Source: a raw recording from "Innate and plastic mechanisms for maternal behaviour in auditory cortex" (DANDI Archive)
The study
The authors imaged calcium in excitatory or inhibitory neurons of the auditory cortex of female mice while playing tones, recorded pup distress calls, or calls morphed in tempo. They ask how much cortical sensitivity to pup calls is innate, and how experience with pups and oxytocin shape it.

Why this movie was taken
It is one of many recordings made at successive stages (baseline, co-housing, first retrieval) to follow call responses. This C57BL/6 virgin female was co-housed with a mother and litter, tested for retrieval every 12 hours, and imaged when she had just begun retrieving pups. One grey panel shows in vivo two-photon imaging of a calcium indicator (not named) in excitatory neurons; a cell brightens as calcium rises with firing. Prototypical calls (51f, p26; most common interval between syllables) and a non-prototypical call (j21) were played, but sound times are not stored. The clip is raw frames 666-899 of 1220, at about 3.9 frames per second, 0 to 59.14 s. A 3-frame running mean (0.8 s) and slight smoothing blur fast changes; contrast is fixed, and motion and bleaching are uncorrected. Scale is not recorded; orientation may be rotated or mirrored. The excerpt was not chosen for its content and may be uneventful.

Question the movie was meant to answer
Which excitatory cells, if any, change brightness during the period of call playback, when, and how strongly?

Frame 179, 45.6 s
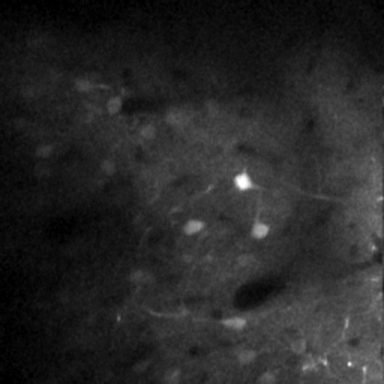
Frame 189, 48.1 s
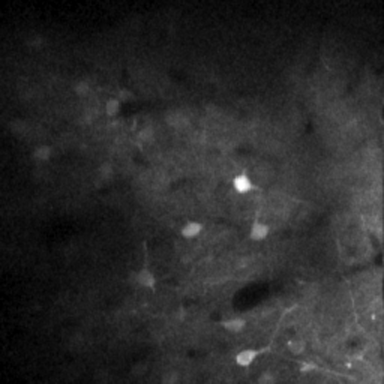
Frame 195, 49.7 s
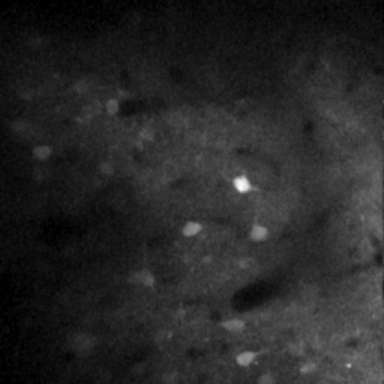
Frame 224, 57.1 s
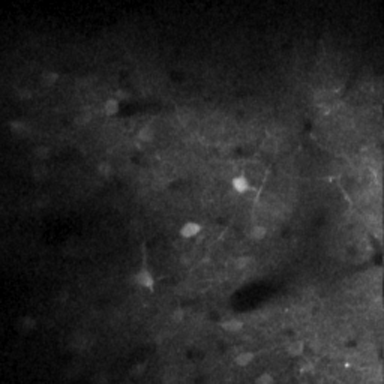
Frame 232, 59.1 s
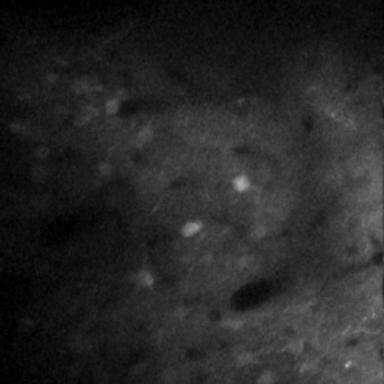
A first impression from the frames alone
Apical dendrite of the central cell may light up without its soma. Seen: at 57.1-57.3 s a straight oblique process is clearly brighter than the central soma, which has sunk nearly into the neuropil and does not rise by 58.4 s. My notes assigned it to a deeper cell or refocusing. In the close-ups, however, its position and slant match the segment of the central cell's own apical dendrite seen at 15.1-17.9 s, and a faint line leads down toward the soma. Known: pyramidal dendrites can produce local calcium events through NMDA or calcium spikes without somatic spiking. Inference: this may be a dendrite-restricted event, unlike the earlier bursts, in which soma and dendrite rose together. A different dendrite crossing the same place, or a focus change, remains possible.

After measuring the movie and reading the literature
Dendrite lit alone probably belongs to another neuron
A thin line that lit up at 57 s while the nearby cell body stayed dark runs about 3 pixels beside that cell's own dendrite and stayed dark in 7 of the cell's 9 bursts, so it is more likely another neuron's dendrite crossing it, although a dendrite-only event is not excluded.

Pyramidal dendrites can produce calcium events without their soma (established knowledge). The first reader asked whether the central cell did so at 57 s. The event is real: one straight oblique process brightens, peaks at 56.8 s and fades by about 58.5 s while the soma only declines. No control line of 3,000 matched its contrast.

Whose process is it? The segment it was matched to, at 15.1-17.9 s, is a composite: two lines lie side by side at frames 71-72. The 57 s process follows the right-hand one, crosses the trunk, and continues about 3 px left of the trunk axis in 3 of 3 frames measured. A second recording of the same field shows the same path in 2 of 2 frames. Central-cell bursts put the trunk within 0.4 px of its axis in 7 of 8 measured, the eighth being unusable. Over both movies the line stayed near baseline in 7 of the central cell's 9 transients. This favours another neuron's dendrite crossing the cell's own, at about 70%.

Several results speak against that. The displaced lower path is resolved in only 2 of 4 soma-silent episodes. In the second recording, frames 27-30, the trunk region rises by 28.5 units without the soma, and its lower part is on the trunk axis, as a dendrite-only event would be. The trunk also rises at frame 152 while the soma decays. The line joins the central cell in 2 of 9 transients. A horizontal process that I first took as part of the same arbor often lights independently, so it no longer counts. Texture correlation dips modestly at 57 s, so a small focus change contributes or cannot be ruled out. No second soma was found, and published work allows back-propagated calcium to fail in single branches.

Processing: the 3-frame mean blurs timing to about 0.8 s but cannot move a line sideways. The 3 px displacement is about 2 raw pixels after the 1.5-fold enlargement and light smoothing, so the two lines are only just separable. The soma is near the display ceiling in some bursts but far below it at 57 s. Each clip covers 234 of 1,220 raw frames, so the counts are small.

What is seen is one line with its own path and, mostly, its own timing, in one field of one mouse. Ownership by a second neuron is inferred; cause and relation to pup calls are untested. Overlapping dendrites mimicking local events are already described (PMC6974354), so nothing new is left beyond this instance. The source paper itself could not be read.

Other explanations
1. Dendrite-only event in a branch of the central cell, about 20%. For: overlap at y 190-200; line and cell active together in 2 of 9 transients; in rec_15980714 frames 27-30 a bright spot and the trunk light without the soma, at -2 px in the upper half but -0.2 px (on axis) at y 211-218; the trunk also rises by 19.5 at frame 152 while the soma decays; and back-propagating calcium can fail in particular layer 2/3 branches (PMC8979587, opened), so silence in bursts is not decisive. Against: at the 57 s event itself the trunk axis does not rise and the continuation bypasses it.
2. Focus change, about 5%. For: static-texture correlation dips from 0.94 to 0.86-0.87 at frames 221-225, though less than in frames known to have moved (0.77-0.85) and it stays near 0.88 after the line fades; axial shift was not measured directly. Against: the central trunk, left branch and soma do not change with it, and the same line returns in another recording.
3. Lateral dendrite of the middle neuron, about 4%. For: rises at rec_15980714 frames 34 and 225 coincide with middle-cell bursts. Against: the middle soma is flat or falling at 57 s, and its 33-48 s burst does not light the line.
4. Noise or display artefact, under 1%.

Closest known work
Nearest: PMC6974354 (passages opened). It reports about 3% branch-specific transients in V1 layer 5 tufts, warns that dendrites of other labelled neurons can produce apparent local signals, and excluded overlapping ROIs. Same: the confound proposed here. Differs: V1, sparse label, reconstructed cells. What is left as new: nothing beyond one more instance.
PMC8815790 (passages opened): false transients in a soma mask from a neighbouring dendrite; similar misassignment, different structure.
PMC8979587 (passages opened): branch-specific failure of back-propagating calcium in layer 2/3 cells; supports rival 1; not an in vivo recording of this kind.
PMC6664352 (abstract only): review of interpreting calcium signals by compartment.

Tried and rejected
Shared arbor: a horizontal process near y 176 brightens with the line in the main clip at frame 223 (6.4) and in rec_15980714 at frame 132 (6.9), but it also peaks alone (main frame 116, 11.6, line 2.6) and stays low during line rises at frames 34 (1.7) and 225 (1.2); whole-movie correlation is 0.61 in main and -0.03 in the other. I no longer use it as evidence for a second cell.
Source soma by regression maps: none covaried in both episodes.
The broad lower-left ROI is contaminated by the trunk during bursts, so ridge position was used.
My earlier figures for the line's change during bursts (-0.3 to 1.2) used a narrower window; with the peak window of a check they are up to 4.3.
Registration of rec_15980701 failed.

